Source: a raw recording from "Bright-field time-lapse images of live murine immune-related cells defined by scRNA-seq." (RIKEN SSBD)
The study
Single live mouse cells were filmed in bright field, then isolated by an automated cell picker and profiled by single-cell RNA sequencing, which gave each cell its type. One set covers three cell lines (T cell, leukemia, hematopoietic progenitor), apparently imaged as a mixture (inferred from the file name); another covers primary blood CD4+ T, CD8+ T and B cells.

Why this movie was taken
It is one of many recordings in a collection pairing live-cell images with sequencing-defined types; it was not chosen for a particular event and may be uneventful. This cell was typed as T cell line. No treatment, stimulus or control is recorded; medium, temperature and substrate are unknown. Greyscale transmitted light, Nikon Ti2-E, 20x objective, one focal plane, no fluorescent marker; brightness is optical contrast and depends on focus. 30 frames, 1 min apart, 0 to 29 min. Single panel, 32 x 32 µm, enlarged 4x from 100 x 100 px (0.08 µm per pixel as shown), so fine detail is interpolated. Contrast is fixed; no frames were dropped or averaged. The crop appears re-centred on the cell in each frame (inferred), so travel across the dish cannot be read.

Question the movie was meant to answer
What do the outline, size and internal bright-field texture of this cell look like over 29 min, and do they change?

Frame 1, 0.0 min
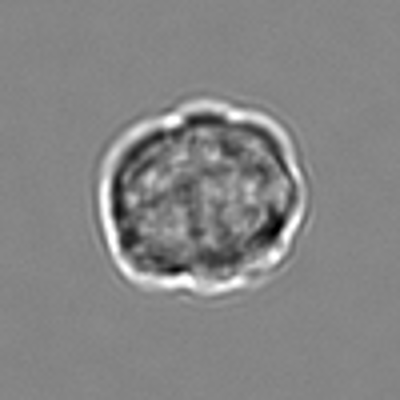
This is a single mouse cell of a T cell line, later picked and typed by its RNA. Proliferating lymphoid lines generally have a large nucleus within a thin layer of cytoplasm packed with mitochondria, vesicles and ribosomes. Beneath the plasma membrane, a cortex of actin and myosin II sets the shape: its tension rounds the cell, while local weakening or detachment lets cytoplasmic pressure push the membrane out as a bleb, and local actin assembly can drive broader protrusions. With no recorded stimulus, the movie probes how much this cell remodels its surface and contents unprompted over 29 min.

The cell is now rounded, about 15–16 µm across, without a long uropod or a spread lamella, so it is neither clearly polarised nor flattened for crawling. Its cortex is not uniformly taut, however: shallow bulges separated by notches interrupt the outline, probably low blebs or small protrusions, though one frame cannot show whether they are growing or retracting. The continuous, sharp refractile margin suggests an intact surface. Granular contents fill the interior, probably organelles overlapping the nucleus, but no nuclear border is resolved. A faint dark central band is too indistinct to call aligned chromosomes, so cell-cycle stage remains open.

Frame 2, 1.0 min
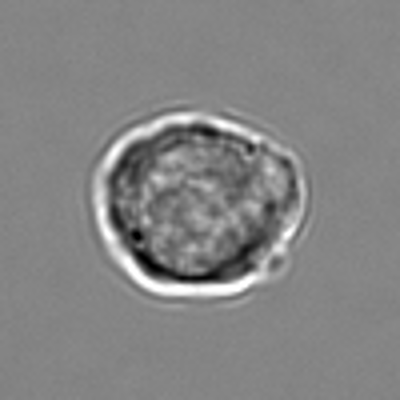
The cell has reshaped its surface within a minute, so at least some of the bulges are short-lived. The low bulge capping one side and the notch opposite it have smoothed out, as expected where actin and myosin II rebuild a cortex under a bleb and pull the membrane back in. Meanwhile, a broad shoulder pushes out at one end, and just beside it a small round bud, about 2 µm wide, sits on the margin where the outline was already irregular. It is probably a bleb, though an attached vesicle is possible. Overall size barely changes and the cell becomes slightly more oval, which fits contents being redistributed rather than swelling. A loose cell could also have rolled, bringing other bulges into profile.

The faint central band has gone, weakening the idea of aligned chromosomes. A rounded granular core now stands out from a darker rim, possibly the nucleus within thin cytoplasm, but a focus shift could also reveal it.

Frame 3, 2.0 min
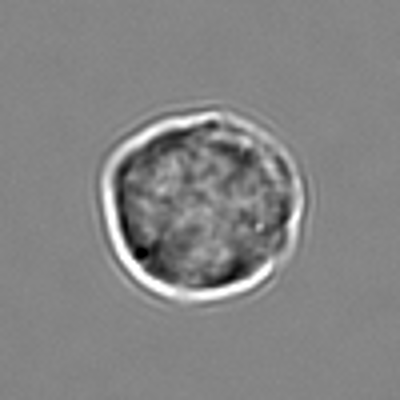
The cell pulls in one bulge while another part of its surface lifts, so it rounds up overall without its whole cortex becoming uniformly tight. The broad shoulder subsides, shortening the long axis from about 17 to 16 µm, and the small bud no longer stands out; only a step in the margin remains there. A bleb reabsorbed by a rebuilt actomyosin cortex would fit, though the bud could have detached or left focus.

Beside the old shoulder, a low, thin-edged crescent now runs along the margin, with a brighter line beneath it. This may be membrane lifted off its cortex, or a shallow actin-driven fold. One dark granule, about 1 µm across, stays near the opposite edge, perhaps a lipid droplet or dense vesicle. If it is the same granule, the cell has not rolled far in the image plane, which favours real remodelling.

The rounded core has blurred into the general texture, leaving the nuclear reading unsupported.

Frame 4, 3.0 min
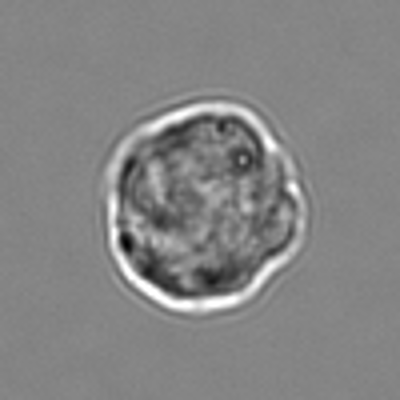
The cell lengthens along a new direction while its protruding activity shifts along one side. Its long axis, which had run toward the old shoulder, now lies roughly at right angles to it and measures 16–17 µm, and the outline grows by roughly 1 µm along it while changing little across it. Projected area rises by about 5–9% within the minute. A cell rolled within the image plane would turn its contents too, but the texture matches its predecessor best without rotation, so real reshaping, perhaps with some flattening against the dish, is more likely; depth is unseen.

The low crescent is replaced by a rounded shoulder, and the margin step beside it becomes a distinct bulge about 5 µm across, set off by a notch on either side. The bulge contains granular material, so cytoplasm as well as membrane probably occupies it. Pressure pushing through a locally weak cortex, or actin assembly beneath the membrane, could produce this; the notches may mark where the cortex stays anchored or contracts.

The dark granule, if the same, stays on the opposite side but now abuts the margin. A ring-shaped body with a bright centre appears beneath the shoulder, probably a vesicle or droplet that entered focus or moved there; one frame cannot show that it formed anew.

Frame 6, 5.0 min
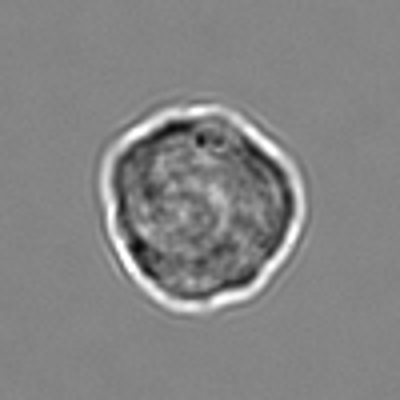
The cell evens out the bulged flank by filling in the notches beside it, rather than drawing the bulge back. The notch nearer the shoulder has shallowed by 4 min while the other stays sharp; by 5 min both have gone from the flank, yet the bulge's front has hardly retreated. This suggests that the cortex let go where it was pinched, or that the bulge spread sideways, more than simple bleb retraction. Its persistence for at least a minute fits cytoplasm held by a partly rebuilt cortex, though actin-driven protrusion is not excluded.

Tension is still uneven: shallow dents now interrupt the margin near the dark granule and farther along from the lost notch, leaving a slightly angular outline about 16 µm across. The dark granule, if the same, has scarcely moved, which argues against much in-plane rolling.

The ring-shaped body is lost from view by 4 min, and two small dark granules lie beneath the shoulder at 5 min; they are probably vesicles or droplets passing through focus, with no evidence that the ring split.

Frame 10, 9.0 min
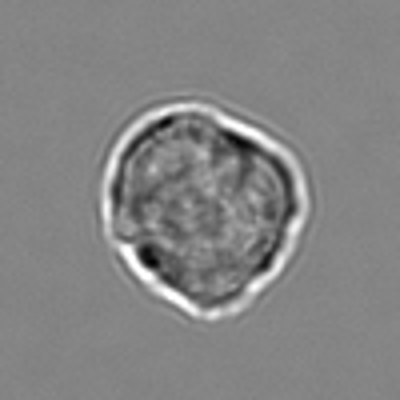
The cell keeps blebbing at changing sites while one end begins to draw out. By 6 min the shoulder swells again, a granule inside it, and a sharp notch returns where it meets the flank, so the earlier smoothing was only a pause. Reuse of this boundary suggests a stretch of cortex that is repeatedly contracted or anchored. At the same time the end away from the shoulder narrows between straightening flanks, and it stays drawn out through 9 min, lengthening the cell to about 17 µm along this axis. This is slower than the blebs, so sustained contraction of the flanks may be squeezing contents toward that end: a weak polarity, although neither front nor uropod is identifiable.

The shoulder sinks back by 7 min while the side holding the large dark granule becomes indented, and by 8 min a pale, granule-poor bulge about 5–6 µm wide projects there by about 1 µm. The dark rim breaks at its base, as if fluid cytoplasm had pushed through a local gap or detachment in the cortex; this favours a bleb over an actin-filled protrusion, though actin is unseen. By 9 min it has shrunk to a pale pocket beside a crease, probably through cortical reassembly and contraction. Blebs in other cells expand within 10–30 s and retract over 1–2 min (PMC4632591), so this timing fits. The dark granule fades at 8 min and returns, probably by shifting in depth.

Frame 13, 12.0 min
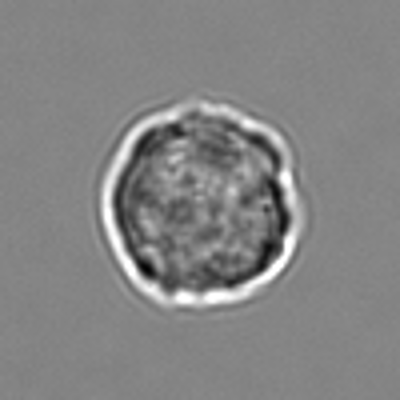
The cell exaggerates, then abolishes, the lopsided shape it has held since about 6 min, so its cortex can draw in a large part of the body as well as raise local blebs. The narrowed end becomes a blunt taper with straight, converging flanks by 10 min, stretching the long axis to nearly 18 µm, and is still pointed though shorter at 11 min. By 12 min the taper has been withdrawn and the cell is about 16 µm across. Uneven actomyosin contraction along the flanks could squeeze contents this way. Having lasted five to six minutes, the tapered end is slower than a bleb and looks like a weak, temporary polarity; its complete withdrawal argues against a stable uropod.

Opposite the taper, a bud about 3 µm wide holds a dark granule at 10 min. It shrinks by 11 min and merges into an uneven margin by 12 min, probably a bleb being reabsorbed, while a fresh notch and low bulges form along a neighbouring flank. The large dark granule fades from its usual site and a similar one is back there at 12 min. The bud's granule is probably a separate body, though rolling cannot be excluded.

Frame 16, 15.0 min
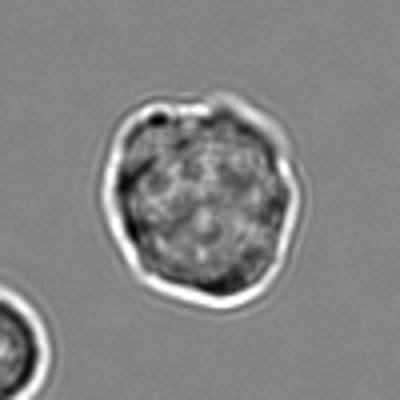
The cell rounds up by 13 min, then loses its smooth outline again, so its cortex still relaxes and contracts locally rather than settling. At 14 min a shallow, thin-edged crescent lifts from one flank, with a second line inside it. This suggests membrane peeled off its cortex, though a shallow actin-driven fold could look similar. By 15 min the crescent is gone and the flank is nearly straight, probably because a rebuilt cortex pulled it flat.

Contraction may also explain the dark crease now cutting inward from the opposite margin and the blunt corner at one end; the long axis reaches about 17 µm. A low, paler bulge with a step at its base rises at the other end. Two dark marginal granules, if the same ones, shift in opposite rotational senses, so in-plane rolling alone does not explain the reshaping.

A neighbouring cell enters view, displaced by several micrometres within a minute relative to this one; which cell moved is unknown. They remain apart, so contact is not driving these changes.

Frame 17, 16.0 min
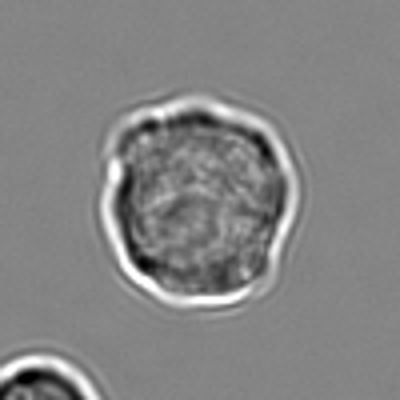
The cell moves its weak, bulging stretches of surface to new places within a minute, while its overall size stays about 16–17 µm. The step at the base of the earlier pale bulge smooths into a continuous low rise, as expected if the cortex there is being rebuilt. Beside the site of the inward crease, a thin-edged shoulder now lifts outward, ending at a bright step in the margin. The crease itself has gone, so it was probably a transient fold or contraction rather than a lasting furrow, and its release may have let pressure push out the neighbouring surface.

The blunt corner at the far end also flattens, and a second low, thin-edged bulge appears next to a new dent. Both new bulges are probably blebs, though shallow actin-driven folds remain possible.

Inside, a faint arc outlines part of a rounded region, perhaps nuclear border or overlapping organelles; the texture has changed enough that a focal shift could reveal it. The neighbour has shifted again but remains separate.

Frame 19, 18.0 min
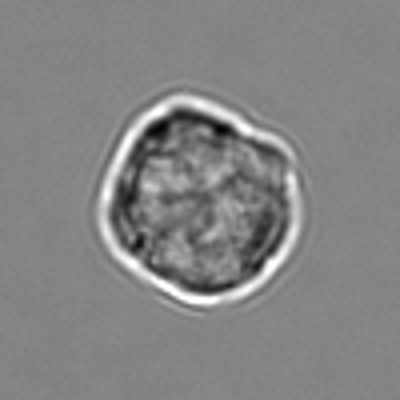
The cell retracts both bulges present at 16 min and raises another elsewhere, so blebbing is still changing sites rather than building a lasting front. The far-end bulge has flattened by 17 min. The shoulder goes more slowly, shrinking to a notch at 17 min and a straight flank by 18 min, as expected if actomyosin rebuilt beneath the membrane and pulled it taut. On the other side, a slight corner at 17 min becomes a bulge about 4–5 µm wide by 18 min, with a notch at one edge and a step in the margin at the other. It is probably a new bleb pushed through weakened cortex. Straight flanks leave the cell angular but still about 16–17 µm across.

Inside, the faint arc is lost by 17 min, so it gives no lasting support for a nuclear border. By 18 min pale patches lie between dark seams, and fine lines parallel the margin on two flanks; surface folds or a focal shift could explain these. The neighbour has left view, yet reshaping continues.

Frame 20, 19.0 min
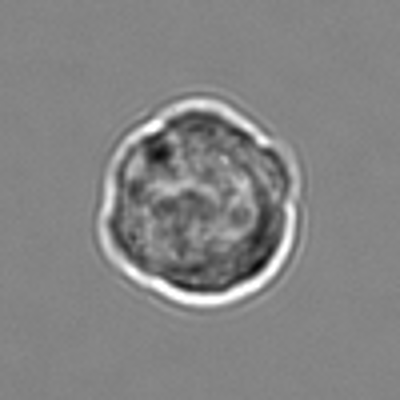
The cell keeps its newest bulge while the straight flanks on the other side loosen into low lobes, so its cortex changes from an angular shape to a scalloped one with little change in overall size (about 16–17 µm across). The bulge has rounded and spread along the margin to about 5 µm wide, with a sharp notch at each end. A dark curved band now runs beneath it and continues along the neighbouring flank. This could be the old cortex left behind as membrane lifted, which would favour a bleb, or the edge of the nucleus. Textured material outside the band suggests that cytoplasm has entered the bulge. New notches on the opposite flank probably mark cortex held back or contracted between yielding stretches.

A dense granule, about 1.5 µm across, now sits inward from a marginal dark patch, perhaps the same body displaced. The pale patches and dark seams have rearranged throughout, which mixing, rolling or a focal shift could explain.

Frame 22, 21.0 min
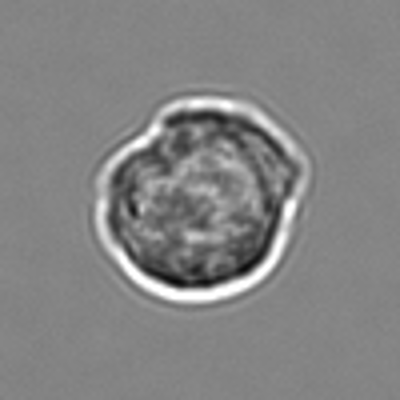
The cell holds one protrusion while pulling in a neighbouring stretch more deeply than any indentation so far, so strong local contraction and outward bulging coexist in one cortex. The flank notched since 19 min has drawn in by about 0.7 µm over two minutes. Focused actomyosin contraction would explain this, and the displaced cytoplasm could help keep other stretches pushed out; the far side meanwhile rounds smoothly.

The bulge present since 18 min loses its upper notch by 20 min and merges with a straightened flank. By 21 min it has become a blunt corner with a sharp step only on its other side. In cytotoxic T cells depleted of Arp3, blebs rise in about 19 s and retract in about 32 s (PMC7028084), so a bulge seen in four successive frames is either stabilised by rebuilt cortex or actin assembly, or is renewed between frames.

The dark curved band, patchy at 20 min, still lies about 2–3 µm beneath it. Old cortex under blebs usually disassembles sooner in other cells, so I now lean more toward a nuclear edge or organelle boundary.

Across the cell, a small bulge holding a haloed granule, probably a droplet or vesicle, appears at 20 min and flattens by 21 min. A similar granule then lies about 2.5 µm along the margin, though identity is uncertain. The cell remains about 17 µm across.

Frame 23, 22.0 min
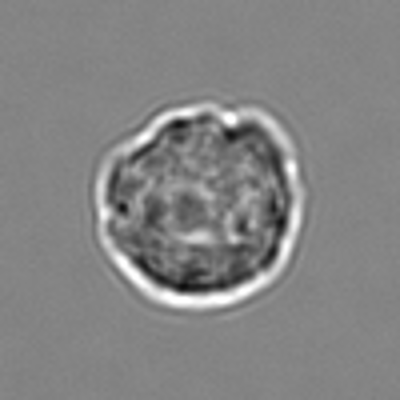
The cell withdraws its most persistent bulge, so even a protrusion held for about three minutes does not become a lasting front. The blunt corner has rounded into the flank, and its sharp lower step is gone, probably because actomyosin contraction drew this stretch in. Near its former upper end, a sharp new notch cuts in, bounding a low lobe about 6 µm wide. The older notch farther around has meanwhile opened into a shallow slope, suggesting that contraction or anchoring has shifted along the surface. The cell stays about 16–17 µm across.

The dark band beneath the corner is no longer separate; only a dark rim close to the margin remains. Membrane pulled back onto an inner cortex could explain this, so my lean toward a nuclear edge is weakened, though focus may have changed.

A bright central patch stays nearly in place, arguing against much in-plane rolling. A haloed granule beyond it, probably a vesicle or droplet, may simply have entered focus.

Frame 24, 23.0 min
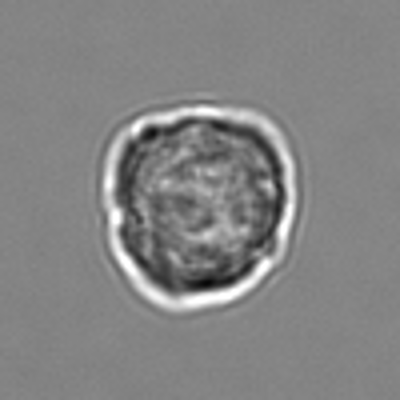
The cell releases the notch that formed a minute ago and tightens at other places, so the sites of contraction or anchoring are as short-lived as the bulges they bound. The sharp notch beside the low lobe has filled in, merging the lobe into a nearly smooth margin. Farther around, the shallow slope left by the older notch has pushed out by nearly 1 µm into a rounded shoulder, probably because its cortex relaxed. A small step on the next flank has meanwhile sharpened, and a low, thin-edged bulge with a step at its base lifts on the opposite side, perhaps a new bleb.

The cell narrows by about 1 µm in one direction, to just under 16 µm, with its greatest length nearly unchanged, and projected area falls by about 5%. This could reflect contraction, thickening in the unseen depth or slight tilting rather than volume loss. The haloed granule and a dark marginal granule fade, probably by leaving focus. The bright central patch dims but stays near its place, against much in-plane rolling.

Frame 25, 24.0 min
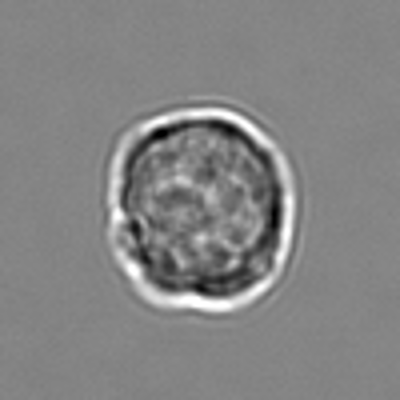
The cell rounds and smooths its upper half while its lower half yields in new places, so tightening and blebbing go on side by side in one cortex. The clearest change is beside the step that sharpened a minute ago: a pale, granule-poor bulge about 4 µm wide now lifts there, with a bright step at each end. A broken dark line runs beneath it, continuous with the rim on either side. This fits membrane pushed off an inner cortex by cytoplasmic fluid, a fresh bleb, and suggests the step marked a weak or strained edge of cortex.

The thin-edged bulge on the opposite side broadens into a low lobe, with an inner band also left beneath it, and a new notch cuts in between the two sites. Overall size stays about 15–16 µm.

Inside, pale arcs now ring several darker rounded patches. Chromatin, nucleoli or vesicles could look this way, but a focus shift may have revealed them.

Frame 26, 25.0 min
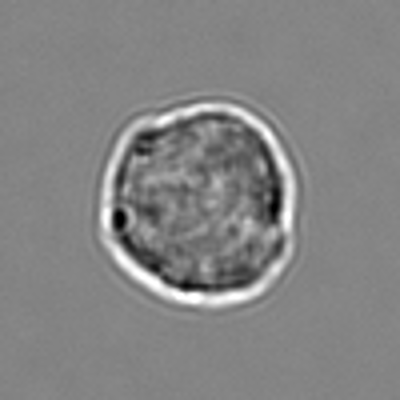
The cell absorbs its newest bulge into the general outline, while cortex that had looked taut folds in elsewhere. The margin over the pale bulge has hardly retreated. Instead the neighbouring flank has moved outward, both steps have smoothed away and the dark rim again hugs the edge, so cytoplasm and rebuilt cortex probably filled the bulge.

A dense granule, over 1 µm across, now presses against the membrane there. A dark body with a similar pale inner edge lay about 1.4 µm deeper at 24 min, so part of the broken line I read as old cortex was probably this granule.

Across the cell, the low lobe becomes a bulge set off by a sharp notch, with a pale gap in the rim at its base, probably a bleb. The notch on the lower margin fills, and a shallow indentation with dark creases cuts into the smooth upper side, consistent with local contraction.

The pale arcs inside have dispersed, weakening the chromatin or nucleoli reading, though focus may have shifted.

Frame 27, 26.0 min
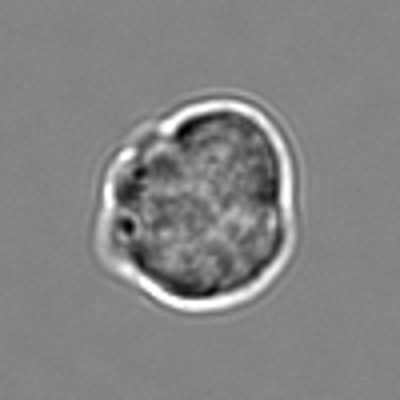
The cell pinches itself into two unequal parts while reopening the flank it seemed to have settled a minute ago. The earlier indentation has deepened into a sharp notch, probably through continued contraction, and the flank on the far side draws in to a shallow waist. Between them the upper part stands out as a broad, rounded lobe whose edge lies about 0.5 µm farther from the cell centre. The pinch is lopsided and shallow, and no separated chromosomes are resolved, so uneven cortical contraction is more likely than a division furrow.

Beside the dense granule, a pale, thin-edged bulge about 5 µm wide lifts; the granule no longer touches the margin, because membrane moved outward while the granule, if the same, shifted inward by just under 1 µm. Fluid lifting membrane off its cortex, a new bleb, fits best and suggests that the rebuilt cortex there stayed weak. Next to the notch, a second faint-edged bulge about 3 µm wide interrupts the bright margin, with a pale arc curving inward beneath. Local contraction may be raising pressure next to weakened cortex, though a surface fold leaving focus could also look this way.

The bulge below the waist stays out. Projected area rises by only 2–3%, favouring redistribution over swelling.

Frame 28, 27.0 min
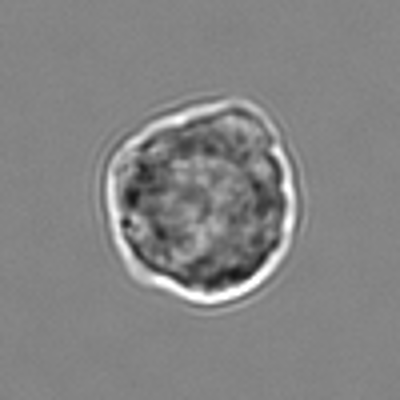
The cell draws in most of its outline while the tip of its upper lobe stays out. Projected area falls by about 7% within the minute, and the cell is about 15–16 µm across. Beside the dense granule, the margin retreats by about 1 µm, leaving only a small crescent lower on that flank. The granule, if the same, has shifted by less than about 1 µm, so the membrane has probably been drawn back to it by a rebuilt, contracting cortex. The sharp notch and faint-edged bulge farther around have become one long, nearly straight flank, as expected if tension spread along cortex that had been pinched.

Where that flank ends, a pale bulge about 5 µm wide now stands out, with a step at its far edge. Its crest has scarcely moved; the lobe on either side of it has sunk, so this is what remains of the broader lobe rather than a large new outward push. The pale contents and faint rim still suggest membrane standing off its cortex, perhaps as contracting cortex pulled away beneath it. The waist on the next side fills in as its lower bulge subsides. The loss of projected area may be thickening in the unseen depth, since whole-body contraction need not change volume.

Inside, a faint arc partly bounds a paler, rounded core, possibly the nucleus, though a focus shift could reveal it.

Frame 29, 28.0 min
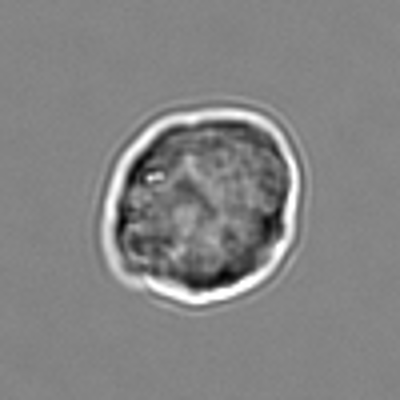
The cell absorbs the bulge at its upper end by blunting the crest and filling out beside it, and refills a stretch it had nearly closed. The crest at the end of the straight flank sinks by roughly half a micrometre while the adjoining flank moves out by 0.6–0.8 µm, and the step between them disappears. A continuous dark rim now follows the rounded margin there, so rebuilt actomyosin cortex probably lines a bulge that has spread sideways and filled with cytoplasm rather than simply been pulled back.

The small crescent on the granule-bearing flank has become a shoulder, moving outward by about 1 µm and ending at a sharp step. Textured material fills it, so cytoplasm has probably followed the lifted membrane. With these two sites out, the cell is an oval about 17 by 15 µm. Across it, a shallow dent with a dark inner wedge suggests new local contraction.

The arc-bounded core is replaced by pale, angled lines around a dark band, so the nuclear reading is again unsupported. A bright, paired-looking body about 1.5 µm long, probably a vesicle or droplet, appears near one margin; it may be a previously dark granule whose contrast reversed with focus.

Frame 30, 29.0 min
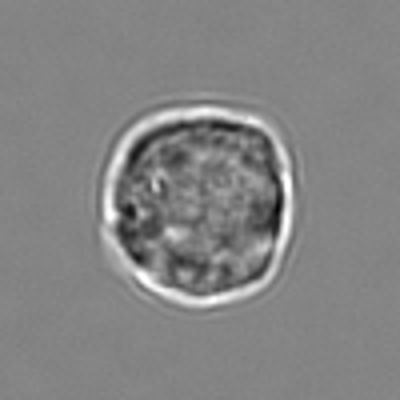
The cell pulls in the shoulder on its lower flank, so this reopened stretch is repaired again, and it ends the movie still remodelling. The bright margin there has moved inward to a nearly straight line. A thin, faint-edged crescent remains outside it, ending at a small notch: probably the last of a bleb being drawn back by rebuilt actomyosin cortex, or part of the bulge above or below focus. A dark granule about 1 µm across now lies just inside the notch.

Elsewhere, the straight upper flank rounds outward by about 1 µm as the side next to it draws in, and the recent dent fills, its dark wedge fading. The paired bright body, if the same, dims but shifts by less than 1 µm, arguing against much in-plane rolling.

Over 29 min, the cell stays about 15–18 µm across. It shows no lasting front, uropod or division furrow, while repeatedly reshaping its surface. The interior changes too much with possible focus shifts to identify the nucleus.

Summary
A lymphoid cell's shape reflects cytoplasmic pressure acting against an actin–myosin II cortex. Where the cortex weakens or detaches, membrane can bulge; where it rebuilds and contracts, membrane is drawn back. This is known from other cells, since neither actin nor myosin is visible here.

This T-line cell remodels its surface throughout 29 min. Low bulges at 0 min change within a minute, and between 2 and 3 min the cell lengthens across its former long axis. A shoulder swells and subsides between 3 and 7 min, and a pale bulge on another side rises at 8 min and shrinks to a pocket by 9 min. Beneath this fast activity, one end stays drawn out from 6 to 11 min, becoming a clear taper at 10 min before the cell rounds by 12–13 min; it is the longest-lived asymmetry. Bulges keep moving between sites; one is present from 18 to 21 min, while a nearby flank draws into the deepest indentation at 21 min. At 26 min a notch and waist briefly pinch the cell into unequal lobes. A granule-bearing flank bulges at 26 and 28 min and retracts each time. Most bulges are probably blebs, although actin-driven folds and some rolling remain possible. No lasting front, uropod or division furrow forms.

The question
The movie answers this partly. The outline is roundish but changes from minute to minute: lobed at 0 min, tapered at 10 min, scalloped at 19 min, and rounder at 13, 24 and 29 min with local irregularities. Projected diameter stays about 15–18 µm, and projected area varies by only a few percent around a steady mean, averaging the same in the first and last five frames; volume cannot be measured. The interior remains granular, with shifting dark granules and pale patches. How much of that change is organelle movement is unresolved, because rolling out of the image plane or focus could produce it; no steady in-plane rotation is detectable. The nucleus cannot be identified reliably. One cell cannot define its type's appearance: of two other cells of this T line in the collection, one kept a smoother, calmer outline and the other was more lobed and active.

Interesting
1. A cortical stretch may stay weak after repair. The granule-bearing flank bulges and retracts twice from 26 to 29 min. Other flanks also bulge once or twice in this period, so two cycles could be chance. Confidence is high for the two bulges, low for a specially weak site. Image actin, active myosin and ezrin with a membrane marker in 3D, then perturb membrane–cortex attachment.

2. The cell keeps remodelling without lasting polarity, apart from the five-minute drawn-out end. This could be a normal weakly adherent state, or a response to handling, light or stress; early apoptosis is not excluded, although no progressive collapse appears. Confidence is high for remodelling, low for cause. In Arp3-depleted cytotoxic T cells, blebs expand in about 19 s and retract in about 32 s (PMC7028084), so one frame per minute may miss whole cycles or join separate blebs. Film every 2–5 s, and compare adhesive and non-adhesive substrates and light doses, with annexin V, a viability dye and longer follow-up.

3. Dense granules sometimes lie beside bulges or notches (9, 24 and 29 min) or inside a bud (10 min). Local flow might carry organelles there, or they might affect the cortex; chance overlap is equally possible. Confidence is low. Label lipid droplets, lysosomes and mitochondria, and test against randomised positions whether arrival precedes bulging.

